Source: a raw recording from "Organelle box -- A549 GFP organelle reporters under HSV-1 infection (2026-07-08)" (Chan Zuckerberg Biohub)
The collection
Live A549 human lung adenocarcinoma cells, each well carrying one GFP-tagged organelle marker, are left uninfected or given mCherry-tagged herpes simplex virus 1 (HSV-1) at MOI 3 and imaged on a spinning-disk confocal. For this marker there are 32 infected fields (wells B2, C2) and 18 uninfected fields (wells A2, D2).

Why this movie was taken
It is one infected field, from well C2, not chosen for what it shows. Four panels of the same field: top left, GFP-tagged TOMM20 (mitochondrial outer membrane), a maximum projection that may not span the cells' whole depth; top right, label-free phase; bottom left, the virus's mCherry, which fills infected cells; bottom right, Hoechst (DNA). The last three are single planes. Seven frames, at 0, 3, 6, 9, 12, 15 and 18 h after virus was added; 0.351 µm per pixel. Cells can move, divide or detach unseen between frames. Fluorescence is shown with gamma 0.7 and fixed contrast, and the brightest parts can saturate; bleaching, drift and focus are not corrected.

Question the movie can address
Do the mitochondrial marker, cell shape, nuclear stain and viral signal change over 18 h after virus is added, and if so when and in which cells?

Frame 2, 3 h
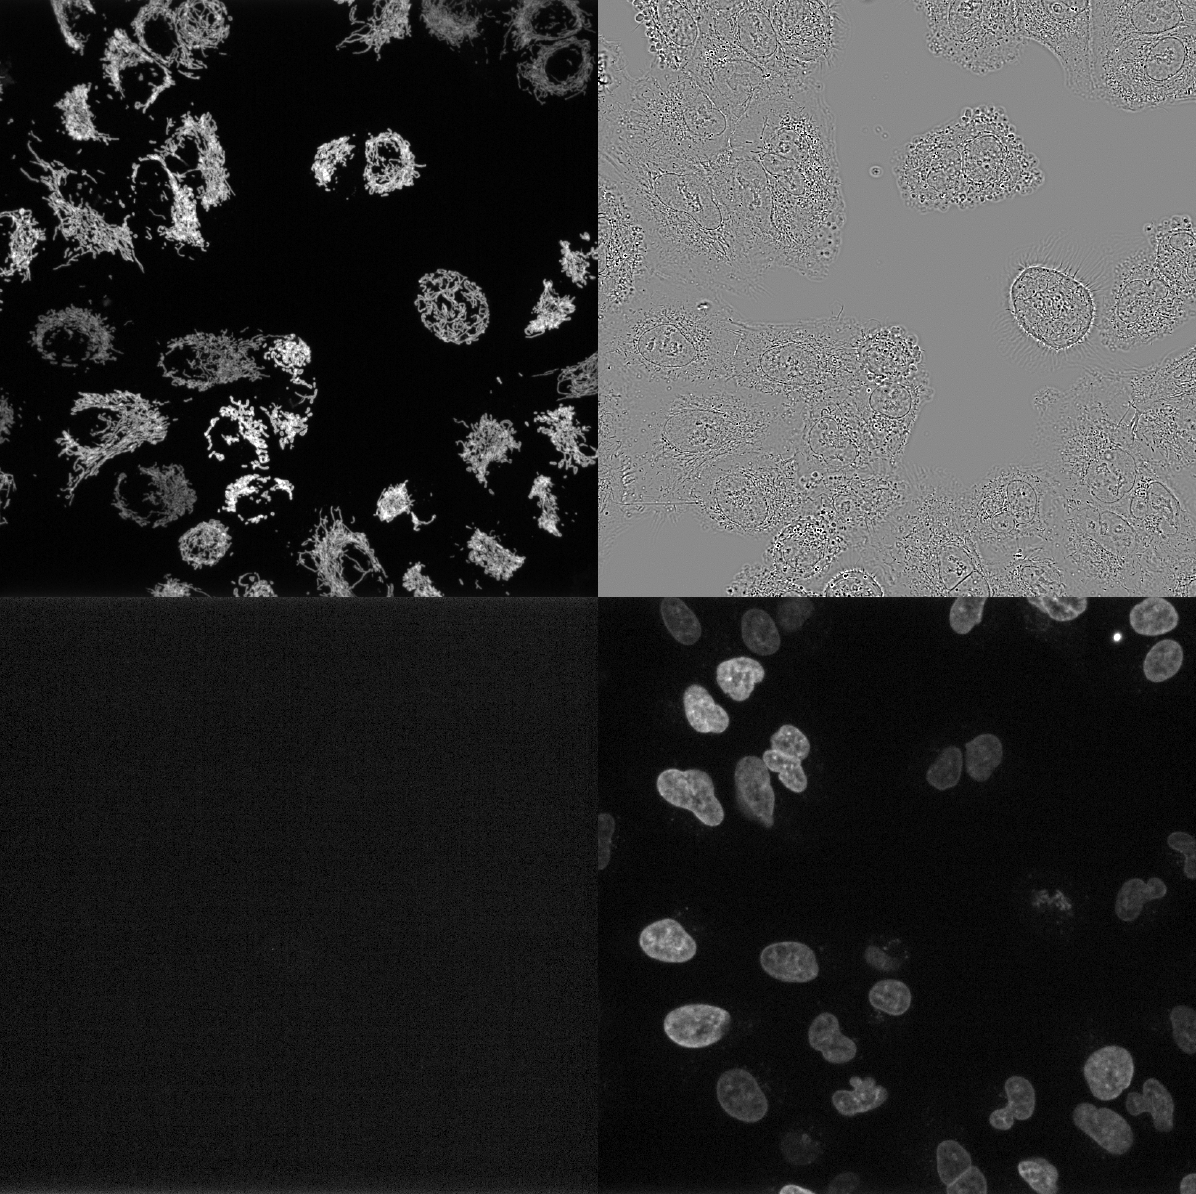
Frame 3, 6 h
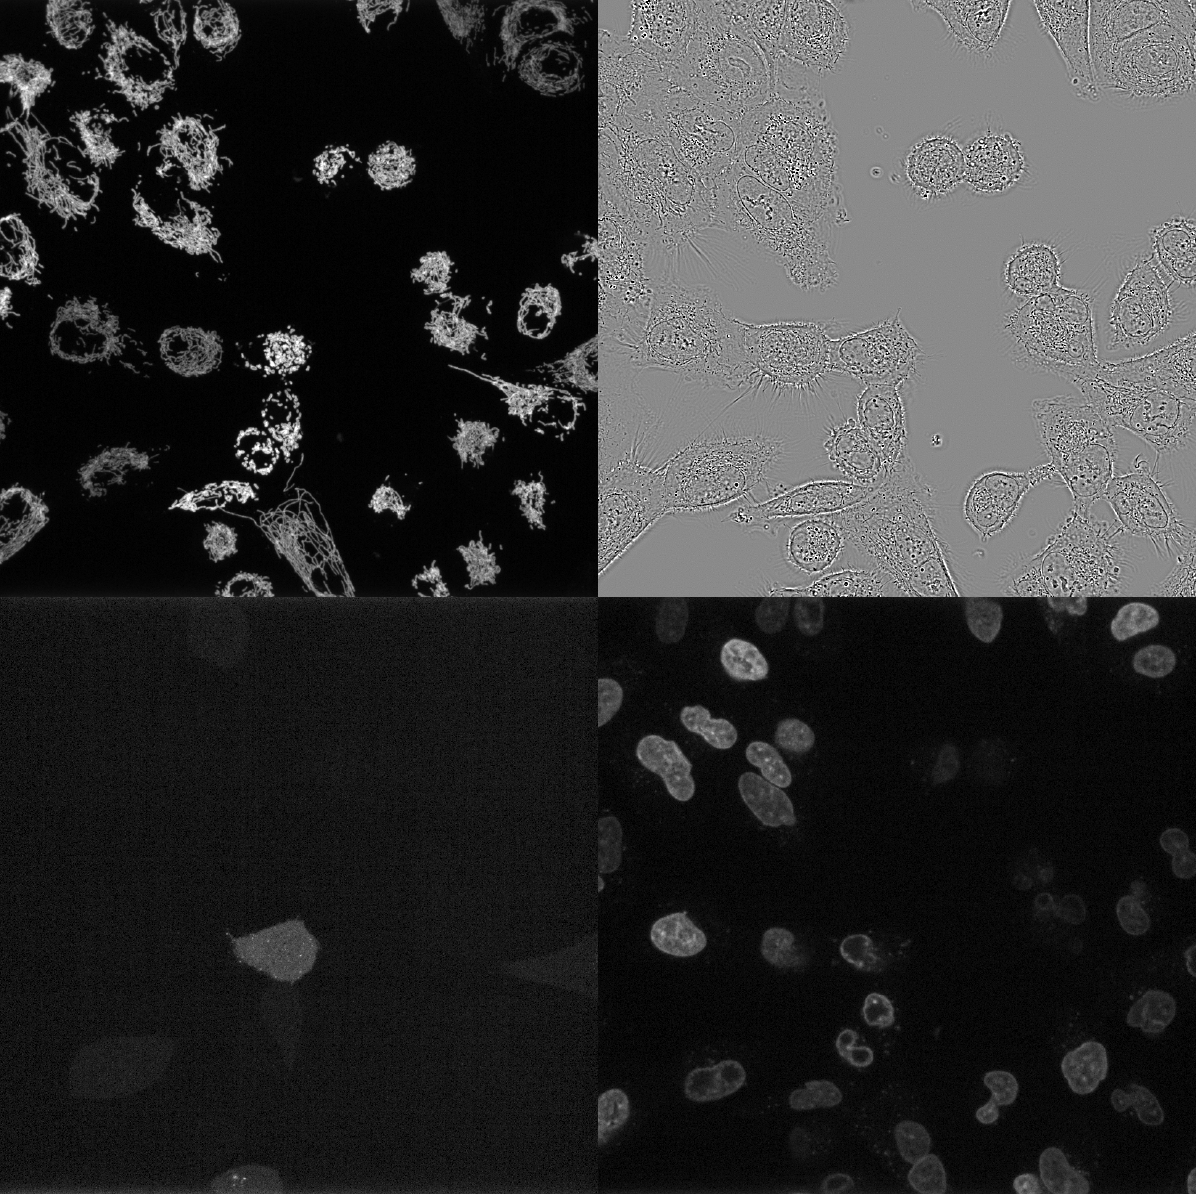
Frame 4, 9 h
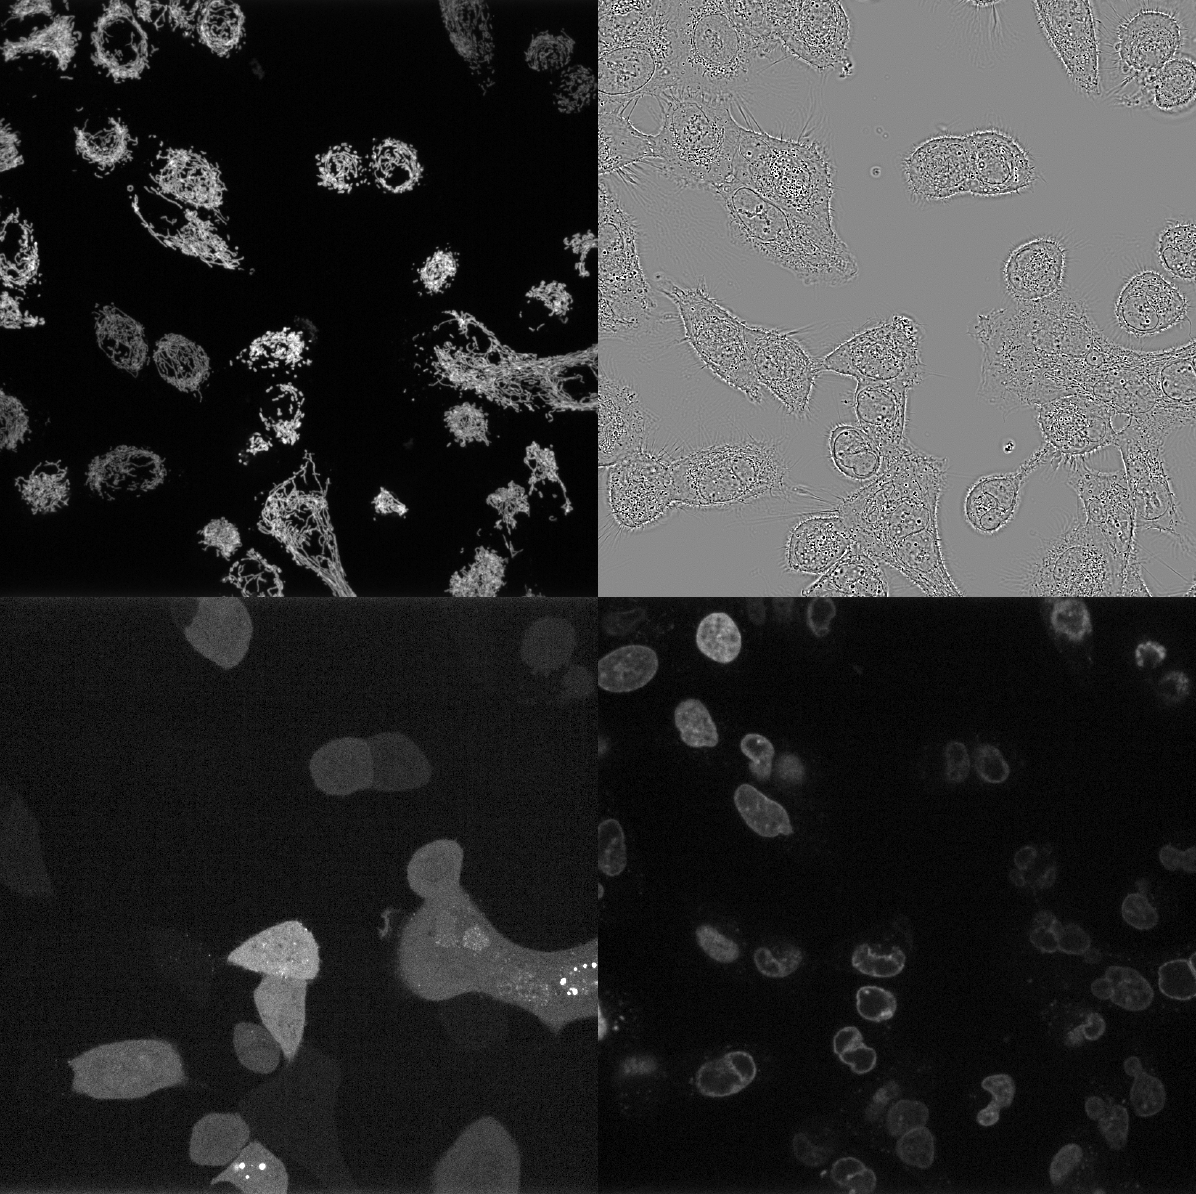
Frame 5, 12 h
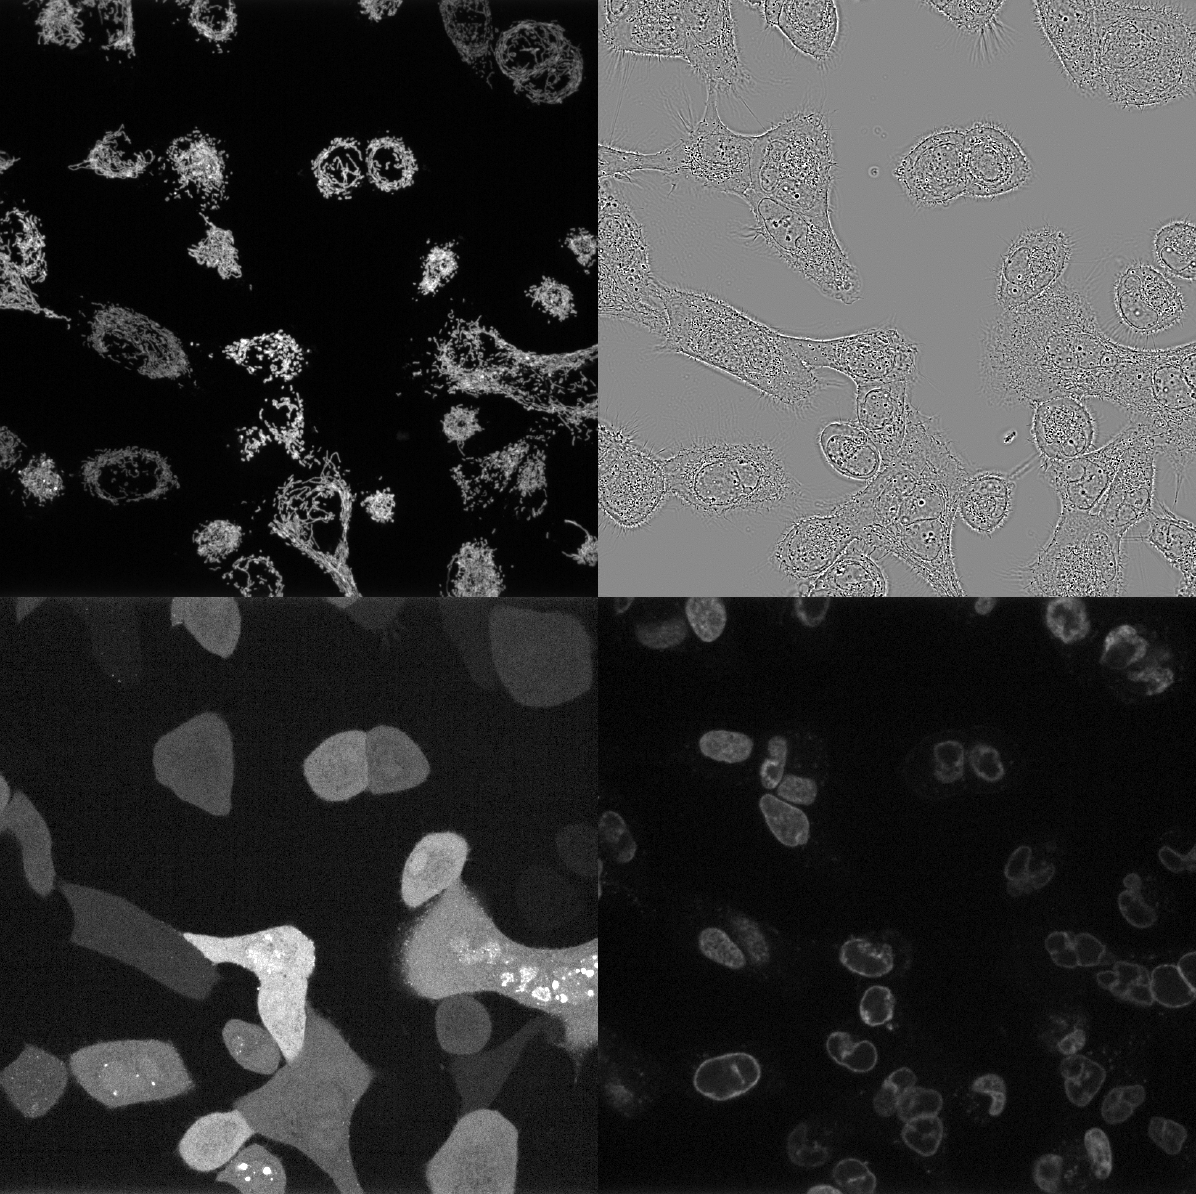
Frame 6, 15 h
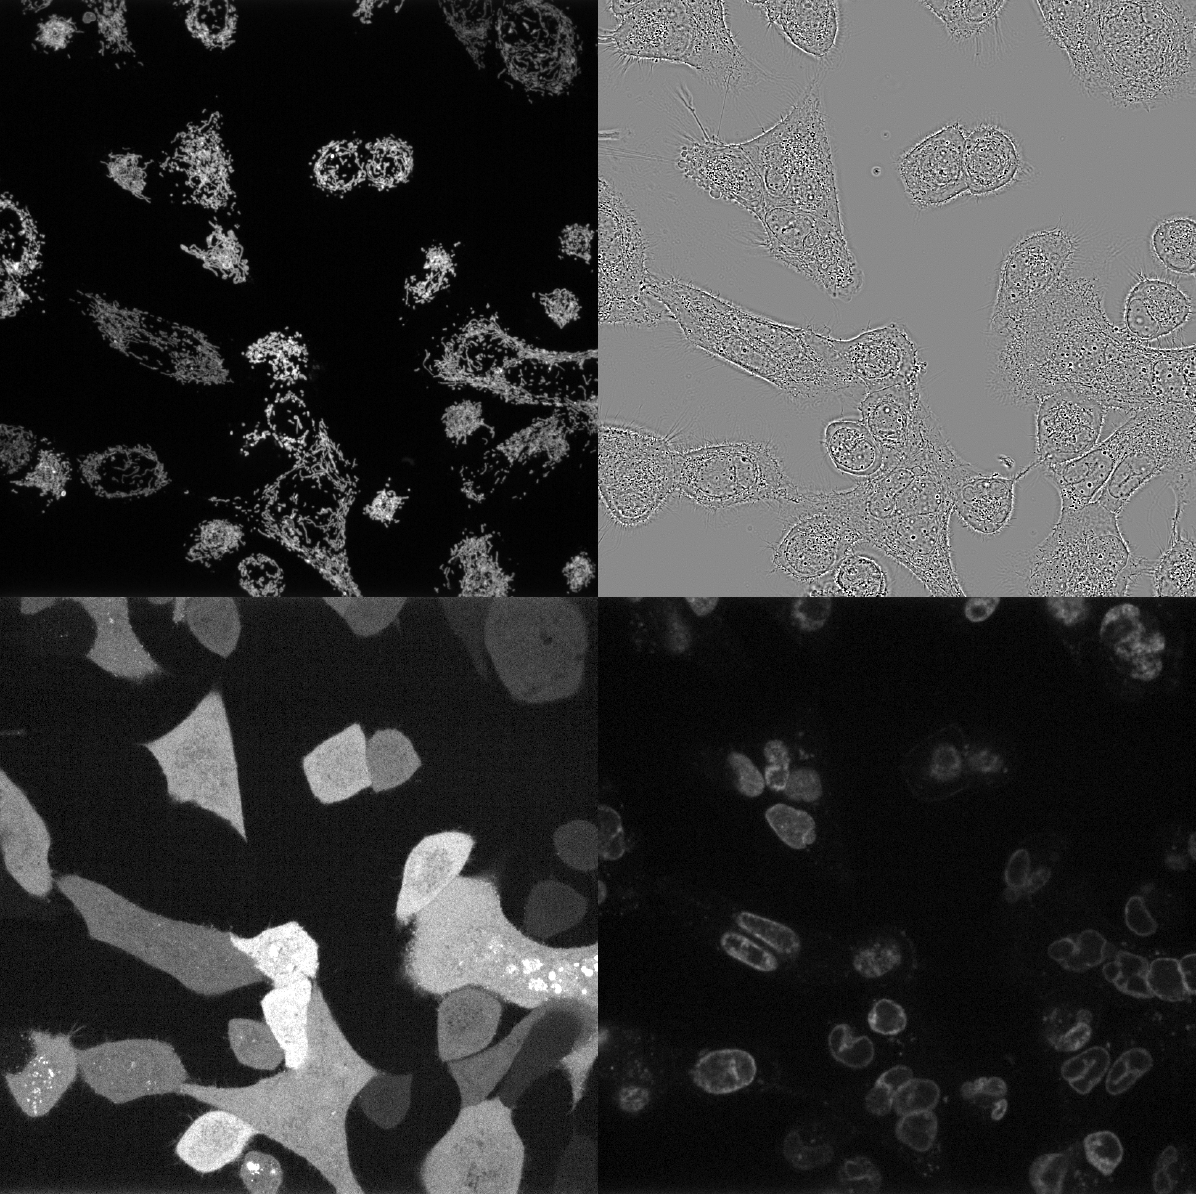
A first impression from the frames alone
A cell vanishes as its neighbour gains a nucleus and about its TOMM20 content, while reporter is still faint. Between 6 and 9 h the spindle-shaped cell disappears as a separate cell. The binucleate neighbour then holds a third, lobed nucleus and total TOMM20 close to the sum of the two cells. Nucleus and marker bookkeeping together argue for fusion rather than detachment. Its mCherry was only faint at 9 h, so fusion would precede strong reporter in the recipient; glycoprotein from the partner or from incoming virions could be enough, which is a guess.

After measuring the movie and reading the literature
Herpes-infected cells merge before viral reporter brightens
Between 6 and 9 hours after herpes simplex virus was added, one lung cell appears to have merged with a neighbour that already had two nuclei, pooling nuclei and mitochondria when the virus's red reporter was undetectable (6 h) or only faint (9 h).

HSV-1 fusion proteins sometimes join infected cells. Did a spindle cell that disappears between 6 and 9 h fuse with the binucleate cell beside it, before strong reporter?

First, what could not be tested: there is no z-stack, membrane label, finer sampling or drug arm, so neither the fusion event nor its cause is seen. TOMM20 is a maximum projection, so two overlapping cells would also sum correctly; the 94% does not by itself separate fusion from overlap. Blob tracking also gives twofold jumps in uninfected fields (3 of 50 tracks), and Hoechst totals are not conserved.

What is seen: at 6 h the spindle cell has its own outline, bright mitochondria and a lobed nucleus. At 9 h the outline is gone and a lobed third nucleus lies beside the original two, through 18 h. TOMM20 is 94% of the two cells' sum while the field lost 7%. Mitochondria are brighter on the former spindle side at 9 h and largely even out by 15-18 h. Single-plane mCherry, which projection cannot blend, is similar on both sides at 9-18 h, while touching unfused neighbours differ. Together this favours fusion (about 90%) over overlap (about 5%).

Reporter timing was tested by subtracting the 0 and 3 h signal at the same pixels. At 6 h the partners read +0.69 and +0.29, within empty tiles (0.56, SD 0.49), while positive cells read +9.7 and +11.5. The merged cell is faint at 9 h and bright from 12 h.

Repeats: three clear mergers and one probable in four infected fields, all at 6-9 h, found by eye. One is in the same field, one in field_B_2_13 from the other infected well (705 + 647 becoming 1277), the probable one in field_C_2_3; none in field_B_2_7. Against a tidy picture, a cell next to the field_B_2_13 pair dropped from 821 to 467. Both partners were reporter-negative in 2 of 3 clear mergers; the third had a positive partner, and the probable one a weakly positive partner. None was seen in two uninfected fields, a weak negative.

Cause is inference. Newly made glycoprotein is favoured; fusion by incoming virions usually acts within 3 h in a permissive strain, and these cells were separate at 6 h. No visible reporter does not mean no viral gene expression, since the promoter is not given.

Nearest opened paper: PMC12499918, where gK-mutant HSV-1 forms syncytia on entry without genome replication in Vero cells. What remains new is only the tracked, organelle-level case in A549. Ordinary in kind, well supported.

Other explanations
1. Overlap of two cells at different depths, about 5%; the main rival, since a maximum projection would sum their TOMM20 by itself. For: the lobed nucleus is defocused at 9 h. Against: single-plane mCherry matches on both sides at 9, 12, 15 and 18 h, no outline in phase, and TOMM20 evens out. Needs the z-stack, not available here.
2. Detachment or migration, third nucleus previously out of plane, about 2%. The only candidate, a round cell at (40,490), is more likely the dimmer cell already at the left edge at 6 h; the spindle would need about 60 µm past another cell. The neighbour showed two nuclei at 0, 3 and 6 h.
3. Failed division of the binucleate cell, about 1%: does not explain the missing cell; the third nucleus keeps the lobed form followed in the spindle.
4. Virus-independent fusion or engulfment, about 2-3%: binucleate cells exist at 0 h; no merger seen in 2 uninfected fields (weak).
5. Mechanism rival, fusion from without by incoming virions, about 15-20%: in a permissive strain it acts within 30-45 min to 3 h, but these cells were separate at 3 and 6 h. A delayed form is not excluded.

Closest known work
Nearest: PMC12499918 (opened, passages): EGFP-reporter HSV-1 in Vero cells; gK mutants form syncytia upon entry at high MOI even with foscarnet, whereas gB R858H needs genome replication. Same: HSV-1 fusion that can precede replication. Differs: Vero, defined mutants, nuclei-in-syncytia counts rather than tracked mergers, no organelle bookkeeping. Left as new: only individually tracked mergers in A549 with reporter state measured before and after and mitochondria followed.
PMC1779275 (opened, passages): ANG path virions, MOI 50, fuse CHO-nectin-2 cells without viral protein synthesis within 30-45 min to 3 h. Differs: strain, cells, dose, much earlier.
PMC5962101 (opened, passages): HSV-1 fusion depends on host PTP1B; wild-type makes large syncytia with salubrinal at 12-18 h in Vero. Differs: fixed endpoints.
PMC7948757 (opened, passages): timestamp HSV-1 reporter, TOM20 imaging in fibroblasts, asynchrony at MOI 3. No fusion in the passages read.
PMC13556964 (opened, passages): review; infected cells fusing with uninfected neighbours is established.
PMC10892784, PMC5271410: abstracts only, not opened; hyperfusogenic gB; progeny within 4-6 h.

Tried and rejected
TOMM20 jump as a stand-alone fusion detector: rejected, 3 of 50 uninfected blob tracks also jump 2.0 fold. Hoechst totals as nuclear bookkeeping: focus-dependent. Detachment to the left edge: judged unlikely. field_C_2_3 upper group as fusion at 12-15 h: ambiguous, boundaries reappear at 18 h, not counted. In field_B_2_13 an adjacent third cell fell from 821 to 467 TOMM20 in the same interval, so outline error or partial loss there is large and its 94% is weaker evidence. Raw 6 h mCherry means with patchy background: replaced by same-pixel subtraction. Repeated frames: excluded, consecutive GFP correlations 0.32-0.55. Not runnable: z-stack, membrane label, finer time, replication block.

